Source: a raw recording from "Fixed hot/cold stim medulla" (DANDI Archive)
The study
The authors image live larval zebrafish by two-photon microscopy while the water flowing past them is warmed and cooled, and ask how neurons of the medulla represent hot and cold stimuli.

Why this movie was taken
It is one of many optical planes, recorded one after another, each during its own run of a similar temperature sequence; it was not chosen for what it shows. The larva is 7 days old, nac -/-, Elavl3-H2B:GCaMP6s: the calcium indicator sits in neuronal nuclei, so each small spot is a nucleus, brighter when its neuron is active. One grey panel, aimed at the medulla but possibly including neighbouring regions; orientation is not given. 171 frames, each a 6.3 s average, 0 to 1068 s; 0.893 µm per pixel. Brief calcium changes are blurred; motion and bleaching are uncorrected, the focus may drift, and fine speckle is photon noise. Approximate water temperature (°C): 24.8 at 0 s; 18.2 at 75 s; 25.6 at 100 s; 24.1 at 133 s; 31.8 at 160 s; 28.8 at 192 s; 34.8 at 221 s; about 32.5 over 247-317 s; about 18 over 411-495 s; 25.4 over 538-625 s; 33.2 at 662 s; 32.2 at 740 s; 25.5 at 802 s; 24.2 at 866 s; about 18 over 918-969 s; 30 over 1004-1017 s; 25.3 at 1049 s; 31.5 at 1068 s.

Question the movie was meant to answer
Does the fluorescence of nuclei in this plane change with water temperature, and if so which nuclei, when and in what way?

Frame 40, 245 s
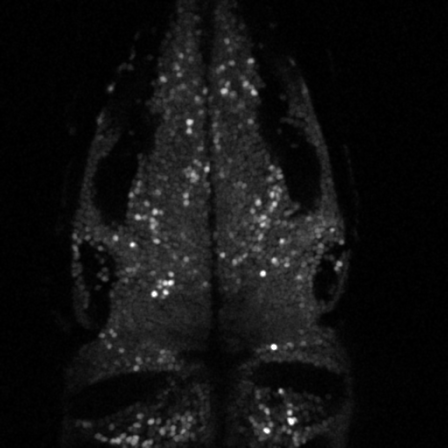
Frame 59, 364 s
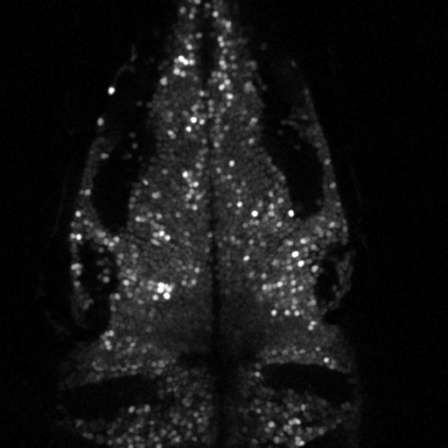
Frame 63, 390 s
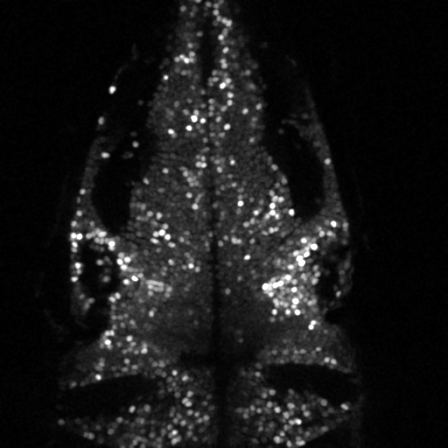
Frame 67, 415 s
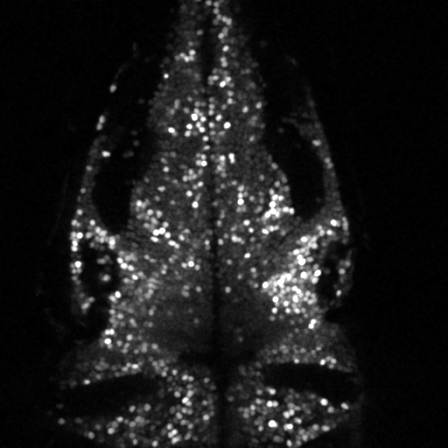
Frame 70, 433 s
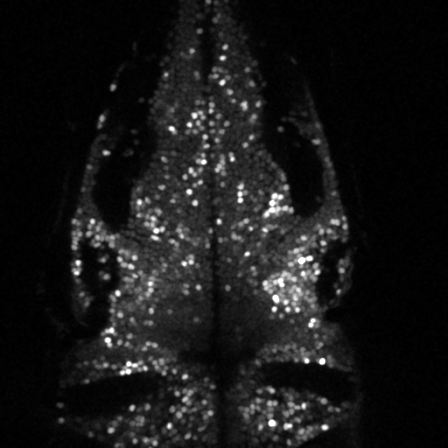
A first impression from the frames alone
A heat-active cluster that stays on well into cooling, as if it stores recent heat. The cluster is intense in both hot holds (239-333 s and 729-792 s) and dark in the similar plane at 25 °C (578-609 s). It is still bright at 364 s and 792 s, when the water has fallen to about 25-27 °C and neighbouring cold cells are already rising, and it is nearly gone by 390-396 s and 829 s. Current temperature therefore does not set its activity: at about 25 °C it is on after heat and off after cold. Nuclear GCaMP6s decay lasts seconds, so tens of seconds of persistence suggests continued firing, probably slow recurrent excitation, a neuromodulatory state or tissue cooling that lags the water. The focal plane moves during each fade, which is the main weakness.

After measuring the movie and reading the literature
A few hindbrain neurons follow recent heat
In one larval zebrafish, a few hindbrain neurons switched on well after the water became hot and stayed on for over a minute after cooling began, so their activity matched the past minute or two of warmth better than the temperature of the moment.

What cannot be decided comes first. No run varied the length or order of heating, no depth stack was available and no behaviour was recorded. Whether these neurons accumulate heat, respond after a delay or report a slow state is therefore untested.

What is seen is clear. A tight knot of nuclei is on in 2 of 2 long hot periods and outlasts both. It is near full brightness at 367 s (24.6 °C) and 801 s (25.6 °C) on cooling, but dark at 25-29 °C on warming. It is also late to start: in the second hot period it is near baseline at 675 s in 33 °C water and takes about a minute more to climb. The three traced nuclei fall by half 70-93 s after cooling begins.

Focus is the main danger, because the plane drifts with temperature and different nuclei pass through it. I used the dim surrounding texture as a depth gauge. As a group the cluster shows on and off states at matched depth and similar temperature, and the second fade happens in place. Nucleus by nucleus the test is weaker: clean in 1 of 3, partial in one and uninformative in the third. In two of the three, signal still correlates with depth score.

At matched depth, present temperature explains 17% of the variance of the three-nucleus mean and a 100 s leaky average 92%; a pure 63 s delay reaches 82%. Each hot episode predicts the other. Response to cooling alone fits poorly, and cold-active cells in the same frames make a long tissue lag unlikely. One cluster nucleus also brightens in brief warm periods, which the model does not predict.

In a separate run of the same fish, three nuclei chosen for persistence follow almost the same course (r=0.91 with parameters fitted here) and have matched off frames. The compact cluster was found in 0 of 5 other movies. Across all six movies 40 of 371 hot nuclei persisted by a simple criterion without depth control. A second fish is not established: fish 90 mostly shows shorter lags and fish 88 is at chance.

'Stores recent heat' is thus partly supported, for a few nuclei in one fish. The record is silent and no source paper was found. The nearest paper I opened describes hindbrain activity outlasting a chemical irritant (PMC7729299); the thermal stimulus and the delay in both directions are what remain new. Randomly ordered heat pulses of graded length with volumetric imaging would settle it.

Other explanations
1. Focus drift alone. For: the plane moves with temperature, nuclei swap in and out, and signal correlates with the depth score at 0.56-0.66 in two of three cluster nuclei even in matched frames. Against: on and off states at equal texture depth, fade in place, plane-11 off frames 112-113 (32.6 °C) matching on frames at 0.82-0.83. It shapes the traces; about 0.15 as the whole cause.
2. Tissue temperature lags the water. Against: cold nuclei in the same frames are half-risen by 355-399 s in the same cooling and half-fallen at a median of 519 s after rewarming from 495 s. Cold-cell thresholds and adaptation are unknown, so this is strong but indirect. About 0.05.
3. Response to falling temperature in warm water. For: both long onsets follow a temperature peak, and the signal rises further once cooling starts at 740 s. Against: it stays on through the flat 32.5 °C hold; level-minus-derivative fits at most 0.42. About 0.1.
4. Slow behavioural or arousal state. For: a step up after the movement at 757 s, and signal at 1002 s with movement. Against: no medial motor burst at the 229-241 s onset, and the 688-750 s ramp precedes the burst. Behaviour was not available; it could also be the mechanism of the leading account. About 0.12.
5. Indicator decay or saturation. The nearly unclipped second fade is equally late, and plane-11 nucleus (173,224) drops from 0.92 to 0.24 in about 13 s. About 0.03.

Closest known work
Nearest opened: PMC7729299 (passages). Larval zebrafish, Elavl3 GCaMP6s: a region of about 20 neurons at the hindbrain-spinal border stays active 5 min or more after a chemical irritant (AITC) is washed out. Same: a small hindbrain group outlasts an aversive stimulus. Left as new here: the stimulus is water temperature, activation is also delayed, both were followed through two hot periods, and the group lies elsewhere.
PMC6936144 (abstract only): hindbrain oculomotor integrator with persistent activity. Same: persistence; different: eye position.
PMC8139836 (abstract only): C. elegans motor feedback sustains activity in a thermotaxis interneuron. Same: thermal and sustained; different: animal and mechanism.
PMC6078208 (recalled id, not in the open collection): slow heat cell types in larval zebrafish brain-wide imaging are recalled from memory only; an untested lead that could reduce the novelty.

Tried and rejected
Same cluster in plane 11: not found. Texture cross-correlation between planes peaked at 0.24 with inconsistent shifts, and a compact group in a similar position is mainly cold-active.
The fixed box outside matched depth mixes in cold neighbours (0.62-0.69 at 895-920 s), so single nuclei and depth-matched frames were used.
Scan of all nuclei against low-passed temperature at r>0.8 (circular-shift null maximum in brackets): this plane 9 of 589 (2), of which 4 detections lie in the cluster; plane 11 7 of 640 (5), not convincing as a count; plane 1 4 of 330 (1); plane 16 0 of 510 (1); fish 88 2 of 318 (3), negative; fish 90 156 of 579 (0), of which 40 have a best time constant of 60 s or more. This scan had no depth control.
Off-time histograms of hot nuclei are mixed by drift and late cold activity and were not used as a test.
The last search was refused.
Could the making of the movie produce it? Averaging over 6.3 s cannot make a 70 s lag. No projection was used: one plane. The inverted display gamma and clipping change amplitude and can hide the start of the first fade. Lack of motion correction and depth drift are the real risk. The temperature trace was interpolated from the listed points, so timing is approximate. One plane and preselected nuclei are an excerpt.

